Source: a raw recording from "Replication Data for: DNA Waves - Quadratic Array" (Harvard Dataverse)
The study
The authors push solutions of purified, fluorescently stained DNA by pressure through a microfluidic channel holding a square array of fixed micropillars, and film them. DNA length, concentration, buffer and pressure vary between recordings. It is cell-free polymer physics: no cells, no enzymes.

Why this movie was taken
It is one of many recordings, made at a nominal 300 mbar; nobody chose it for what it shows, and it may be uneventful. The sample is phage lambda DNA (48.5 kbp), 400 ng/µL in 5x TE with beta-mercaptoethanol (probably 3%). Grey is DNA-bound dye (YOYO-1, per the paper); brightness roughly follows local DNA amount and illumination. Pillars (dark lattice, about 18 µm pitch) and walls are dark. Single panel, widefield, 10x, about 1.60 µm per pixel (inferred), probably mid-array. 206 consecutive raw frames, 21.0 ms apart, 0.00 to 4.32 s of a 119 s recording, exposure 19 ms. When pressure was switched on or off, and the flow direction, are not recorded. Fluid can pass several pillars between frames; single molecules are not resolved. Contrast is fixed within this movie and not comparable with others.

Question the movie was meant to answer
How is DNA fluorescence distributed among the pillars at this pressure, and does that change over time, and where?

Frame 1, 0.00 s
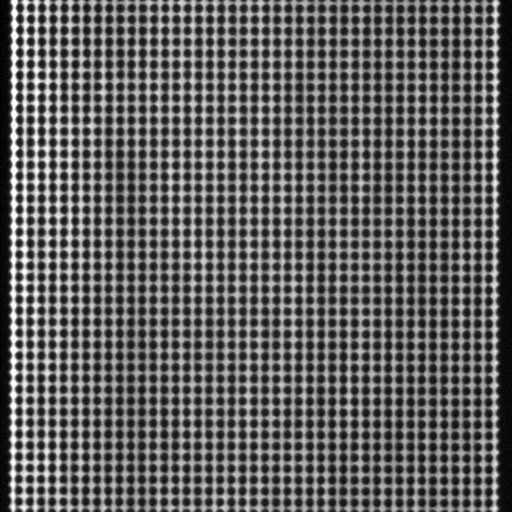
The system is a crowded polymer solution threaded through a fixed obstacle course. Each lambda DNA molecule is about 16 µm long when fully extended, close to the pillar pitch, but at rest it folds into a random coil of roughly a micrometre. At 400 ng/µL, well above the usual estimates of overlap for lambda DNA, neighbouring coils interpenetrate and probably entangle. Under pressure, flow through the gaps can stretch these chains faster than they relax. They then store elastic tension and pull back on the fluid, and in other polymer solutions this can destabilise flow even when inertia is negligible. The recording asks whether DNA stays evenly spread among the pillars or gathers into zones that persist or move.

At this moment DNA fills every gap, with no empty or clogged region, but its distribution is not quite uniform. The stain is strongest in the lanes beside one side wall, with a thinner bright lane along the opposite wall, and a diffuse DNA-poor streak lies about ten pillar columns in from the brighter side. The weak bands run lengthwise, parallel to the walls, which suggests redistribution along the channel axis. Uneven illumination or wider wall gaps could explain the bright edges, and one frame cannot show whether fluid is moving.

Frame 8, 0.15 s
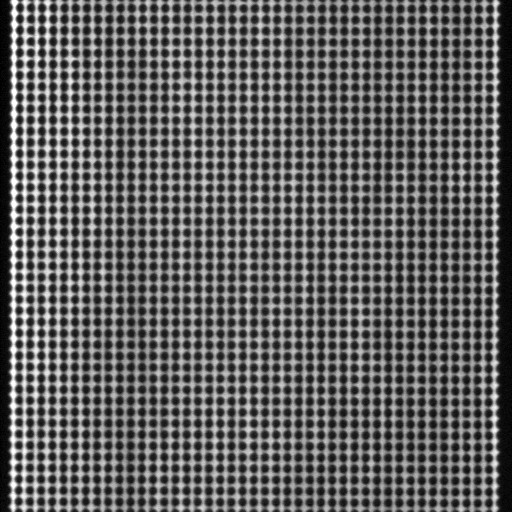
The DNA solution keeps the same broad lengthwise pattern over 0.15 s, while two kinds of fine movement run through it. Faint rich and poor patches a few per cent above or below the mean are carried lengthwise at roughly 1 mm/s, so the fluid is moving and one end of the view is upstream. At the same time neighbouring lanes alternate between slightly DNA-rich and slightly DNA-poor, and this alternation creeps the other way, against the flow, by about three pillar rows in 0.13 s. The rich wall lanes persist, and so does the DNA-poor streak about ten columns in, which is slightly deeper on average.

Diffusion is too slow to explain either: an entangled lambda coil should wander well under a micrometre in this time. Flow explains the drifting patches, but not a pattern that moves upstream. That needs something other than carriage by the fluid, and elastic tension is the likeliest agent. The relaxation time measured for lambda DNA is about 1.4 s (PMC10893274), so chains pass dozens of pillars before they can relax and should stay stretched. The steady wall brightness still fits uneven illumination.

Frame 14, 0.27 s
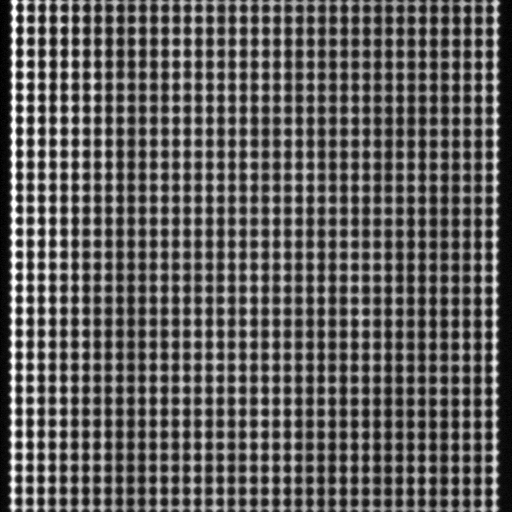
The DNA solution remains weakly banded, and the lane-by-lane alternation continues to travel upstream through it at about 0.4–0.5 mm/s. Each patch of extra or missing DNA is only a few per cent, and its neighbours across the channel tend to have the opposite sign, which is why single frames look like flicker. A broad, faintly DNA-poor patch beyond the streak also moves several rows downstream over this interval. Carriage by the flow and counter-movement of the pattern therefore coexist in the same gaps. The rich wall lanes and the poor streak keep their places.

A gap about thirty columns in from the brighter wall looks DNA-rich at 0.27 s, but it was already about 7% richer than its lane in the first frames, so it is a fixed site and not a passing parcel. A small irregularity in the array, slow local flow or chains held up at a post could each keep it rich; brightness alone cannot choose. Sideways flow driven by elastic tension is a probable source of the alternation, because stretched chains crossing from lane to lane would enrich one as they deplete the next.

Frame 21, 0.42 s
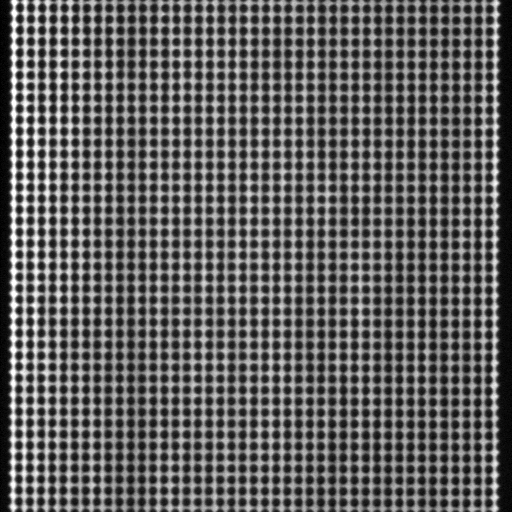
The DNA solution stays in its weakly banded state for another 0.15 s, while its fine texture proves orderly. The short DNA-rich stretches along each lane are the crests of the alternating pattern, and they shift upstream by about three pillar rows every 0.13 s. Finer rich and poor streaks drift past them downstream at roughly 1.3 mm/s, or about one and a half pillars per frame, slow enough to follow at this frame interval. The rich wall lanes remain, and the DNA-poor streak keeps its place.

Steady uneven illumination could explain the broad wall brightness but not this travelling texture. The changes lie mostly in the pockets between successive pillars along the flow: as one side of a pocket becomes richer, the other becomes poorer. This suggests that the stream sways from side to side around each pillar, with the sway passed from pillar to pillar. In similar arrays, DNA orientation switches between left and right at the pillars at high flow speed (PMC10893274), which would fit, although orientation cannot be seen here.

The DNA-rich interior gap noted earlier is still slightly richer than its lane.

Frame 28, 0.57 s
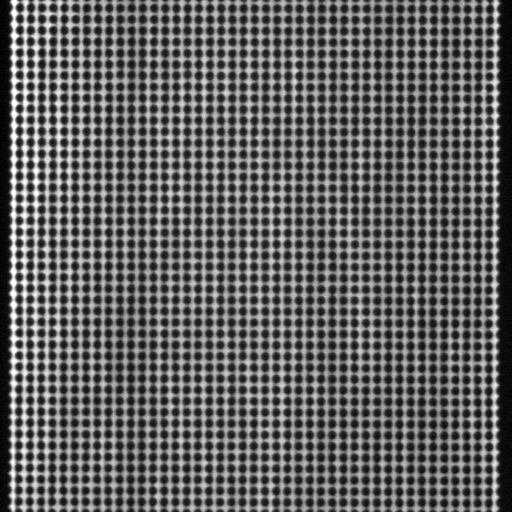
The DNA solution by 0.57 s has carried its alternating pattern through about one full cycle: a typical gap has gone from DNA-rich to DNA-poor and back in roughly half a second. Crests in one lane sit beside troughs in the next, and the whole pattern moves upstream at about 0.4–0.5 mm/s. It is thus a wave, though a faint one of about 3%. It reshuffles DNA between adjacent lanes and leaves the broad bands in place. The wall-side lanes stay DNA-rich, and the DNA-poor streak keeps its position across the channel.

The streak's persistence is becoming more informative. At about 1.3 mm/s, nearly all of the roughly 45 rows in view have been replaced since the start, so the streak cannot be one drifting parcel. Either DNA-poor solution keeps feeding the same lanes with little net sideways mixing, or part of the pattern is fixed, such as uneven illumination. Elastic tension probably drives the alternation, since inertia is negligible in such devices (PMC10603618). Because neighbouring lanes exchange DNA back and forth, the bands can survive it.

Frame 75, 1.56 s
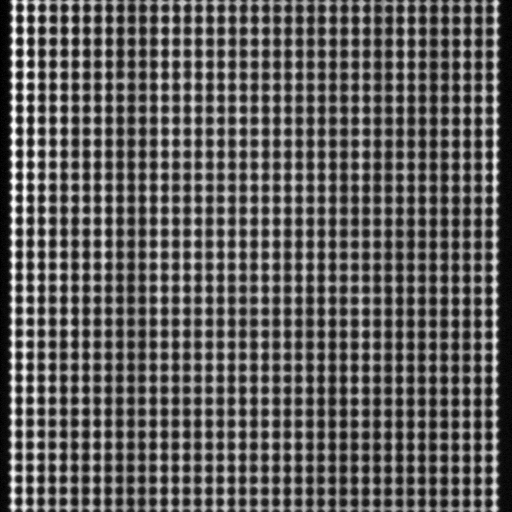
The DNA solution entering beside the brighter wall becomes poorer during this second, and the DNA-rich zone narrows as that fluid replaces what was there. The four lanes nearest the wall fall from about 22% to 16% above the typical lane. The fall begins at the upstream end near 0.5 s and reaches the downstream end near 1.2 s. That delay gives roughly 1.2 mm/s, close to the drift of fine streaks, so the drop is a diffuse front of DNA-poorer solution carried by the flow. The zone shrinks from about six to five columns overall, and to about three at the upstream end. The DNA-poor streak stays about ten columns in, while lanes just beyond it become slightly richer.

Fixed illumination or wider wall gaps could brighten the wall lanes, but neither explains a change that travels, so part of the excess is real DNA. Against this front, the fine wave continues upstream at about 0.5 mm/s with a period near 0.54 s and crests about 15 pillar rows apart. The two move in opposite directions and have different causes: uneven incoming solution for the front, probably elastic coupling between pillars for the wave.

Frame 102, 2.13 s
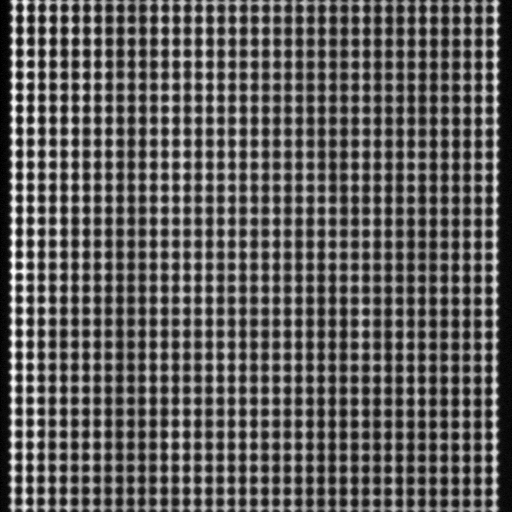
The DNA solution settles into a slightly changed layout: the wall-side zone does not regain the DNA it lost. Its four outermost lanes stay near 16% above the typical lane from 1.56 to 2.13 s. The inner edge recovers only in the downstream half, where moderately rich solution again reaches about six to eight columns inward, while the upstream half stays at three or four. The narrowing was therefore a lasting change at the wall with a partial, local recovery of the edge.

The DNA-poor streak becomes a little shallower, from about 6% to 5% below the typical lane, but it remains distinct because the lanes just beyond it have grown richer. It stays deepest in the upstream half. Diffusion across a pillar pitch would be far too slow, so uneven incoming solution or weak sideways flow is likelier.

The upstream-moving wave is now well ordered, with adjacent lanes opposite in phase over most of the array. It passes through rich and poor bands alike, as expected if elastic coupling carries it and a local excess or deficit of DNA does not.

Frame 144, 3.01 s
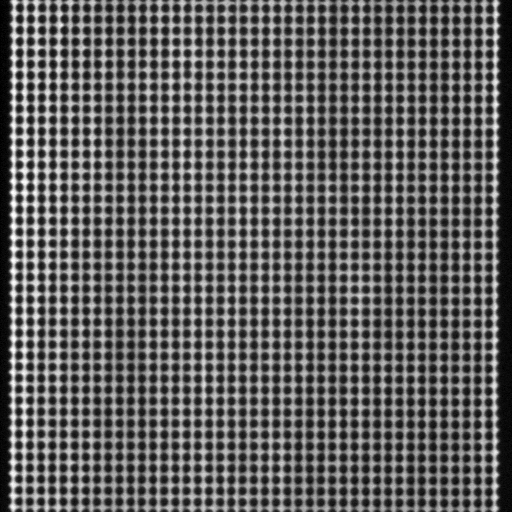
The DNA solution keeps its lengthwise bands through another 0.9 s while the upstream-moving wave continues at the same pace. Wall-lane dimming near 2.6–2.9 s belongs to this travelling pattern, since the dark phase reaches successive rows later in the upstream direction.

The DNA-poor streak continues to fill gently: its darkest lanes rise from about 5% to 3% below the typical lane, although it stays clear against its neighbours. A DNA-rich band just beyond it is about 6% above the typical lane and starts to shift away from the wall late in this interval, by about half a column by 2.95 s. Such slow sideways displacement fits a change in the incoming solution or weak cross-flow.

A second poor lane about thirty columns in, beside a narrow rich one, holds its position throughout. Around it, for some fifteen to twenty rows, the wave is much weaker than elsewhere, and nearby there is a site where a rich stretch gives way abruptly to a poor one in the same lane. A fixed irregularity in the array probably disturbs the flow here and interrupts the pillar-to-pillar coupling that the wave needs; no obstruction itself can be made out.

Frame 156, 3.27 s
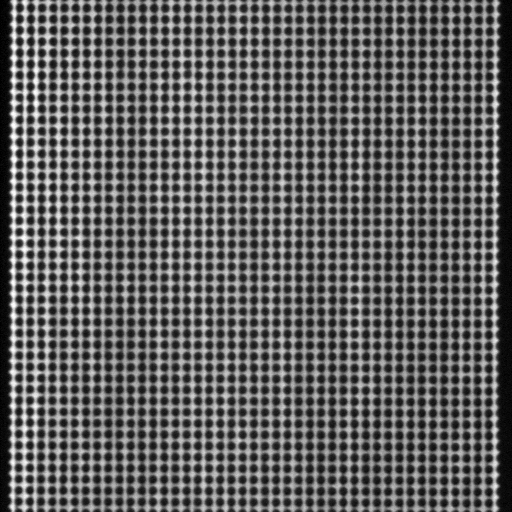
The DNA solution changes little in its broad layout over this quarter-second, about half a wave period, so what alters most is the phase of the alternation. Lanes that were DNA-rich in one stretch become poor and their neighbours rich as crests move upstream at about 0.4–0.5 mm/s. Single frames therefore make the DNA-poor streak look broken or refilled in places. On average, though, its lanes stay about 2–3% below the typical lane: the streak becomes shallower in the third quarter along the channel from the downstream end and deeper in the last, upstream quarter.

The wall-side zone reaches about six or seven columns inward in the downstream half and only three or four in the upstream half, much as before. The rich band beyond the streak is displaced about another half column from the wall. Diffusion could not do this so quickly; fluid brought along the lanes, or a weak net cross-flow, could. The wave itself moves DNA sideways and back, so it can alter local contrast without adding or removing DNA from the band.

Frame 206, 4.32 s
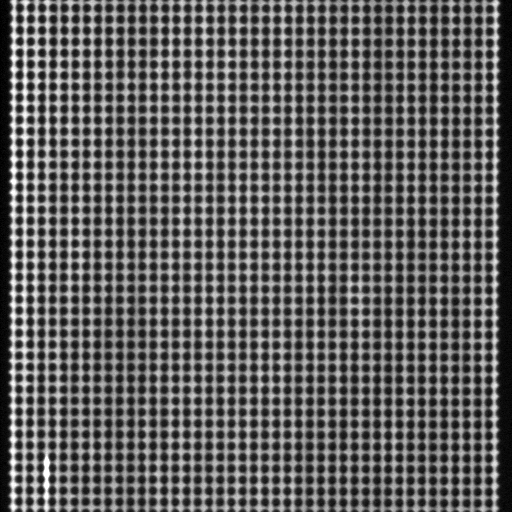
The DNA solution at the end of this interval brings in a brightly stained object along one wall-side lane, between the third and fourth pillar columns. Its tip appears at the upstream end at 4.25 s and advances steadily over four frames at about 1.4 mm/s, or one and a half pillars per frame. This shows the flow direction and matches the drift of the fine DNA patches. By 4.32 s the object spans at least five pillar rows (about 90 µm), with a dimmer tail still leaving the edge. Motion during the 19 ms exposure would smear it by only about 26 µm, so it is truly elongated, several times longer than a fully extended lambda molecule. It is probably a bundle or clump of DNA drawn out by the flow, or a train of fragments; a stained contaminant is possible.

Meanwhile the wave persists and keeps moving upstream, opposite to the object. The DNA-poor streak becomes faintest near 3.6–4.0 s and has partly deepened by 4.32 s, mainly in the upstream half, as the rich band beyond it shifts about one further column from the wall. Poorer solution is probably reaching those lanes again.

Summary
The system is a crowded, probably entangled solution of lambda DNA pushed through fixed posts. Throughout 4.32 s, DNA fills every gap and keeps a weak lengthwise banding: rich lanes beside one side wall, a thinner bright lane at the other, and a DNA-poor streak about ten to twelve columns in. Within these bands two movements run in opposite directions. Fine DNA patches are carried downstream at about 1.3 mm/s. A faint but regular wave travels upstream at about 0.5 mm/s: it dims and brightens each gap by about 3% roughly every 0.54 s, its crests lie about 15 pillar rows apart, and neighbouring lanes are opposite in phase. The solution beside the brighter wall becomes poorer between about 0.5 and 1.2 s, in a diffuse front that arrives from upstream, and does not recover. At 4.25 s a brightly stained, elongated object enters with the flow at about 1.4 mm/s. No clog forms.

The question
The movie answers this largely. DNA is nearly uniform on the large scale, with weak bands parallel to the walls; uneven illumination may account for some steady wall brightness. It changes over time in three ways. The upstream wave fills most of the array throughout; it is strongest in the pockets between successive pillars, where one side gains DNA as the other loses it, and weakest in a fixed patch about thirty columns in. The wall-side excess falls from about 24% to 16–17% by 1.56 s and stays there. The poor streak persists, shallowest near 3.6–4.0 s, while the rich band beyond it shifts about two columns from the wall after 2.6 s. The kymograph's wall-lane dimming is slanted and belongs to the travelling pattern. In single recordings of the same solution, a similar wave appears at 400 mbar (about 2.1 Hz and 0.65 mm/s), none is detected at 100 mbar, and larger rich and poor zones dominate at 750 and 2000 mbar. Pressure history remains unknown, and these frames cover under 4% of the recording.

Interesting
1. *A wave of DNA runs against the flow.* Carriage by the fluid cannot produce this. With a relaxation time of about 1.4 s (PMC10893274), chains pass about a hundred pillars before relaxing, so stored tension probably couples each pillar to the next. Upstream-moving elastic waves have been reported around a single cylinder (cited in PMC10893274). I am sure of the wave and its direction, less so of the elastic cause. Polarization imaging, tracer beads, finer pressure steps and shorter DNA would test it.

2. *Neighbouring lanes alternate, and the two sides of each pocket are opposite.* This suggests a side-to-side sway of the stream around the pillars, possibly an early form of the large DNA waves known in such arrays at higher speed. I am sure of the alternation, not of the link. Higher magnification and a slow pressure ramp would show whether one grows into the other.

3. *The wave fades in one fixed patch.* There, a rich stretch in one lane gives way abruptly to a poor one. A defect in the array may break the pillar-to-pillar coupling. I am fairly sure of the patch, not of the defect; brightfield imaging and a second chip would tell.

4. *An object at least 90 µm long enters.* Exposure smear accounts for only about 26 µm, so it is truly drawn out or a train of pieces, probably bundled DNA. DNase treatment beforehand would separate DNA from a contaminant.

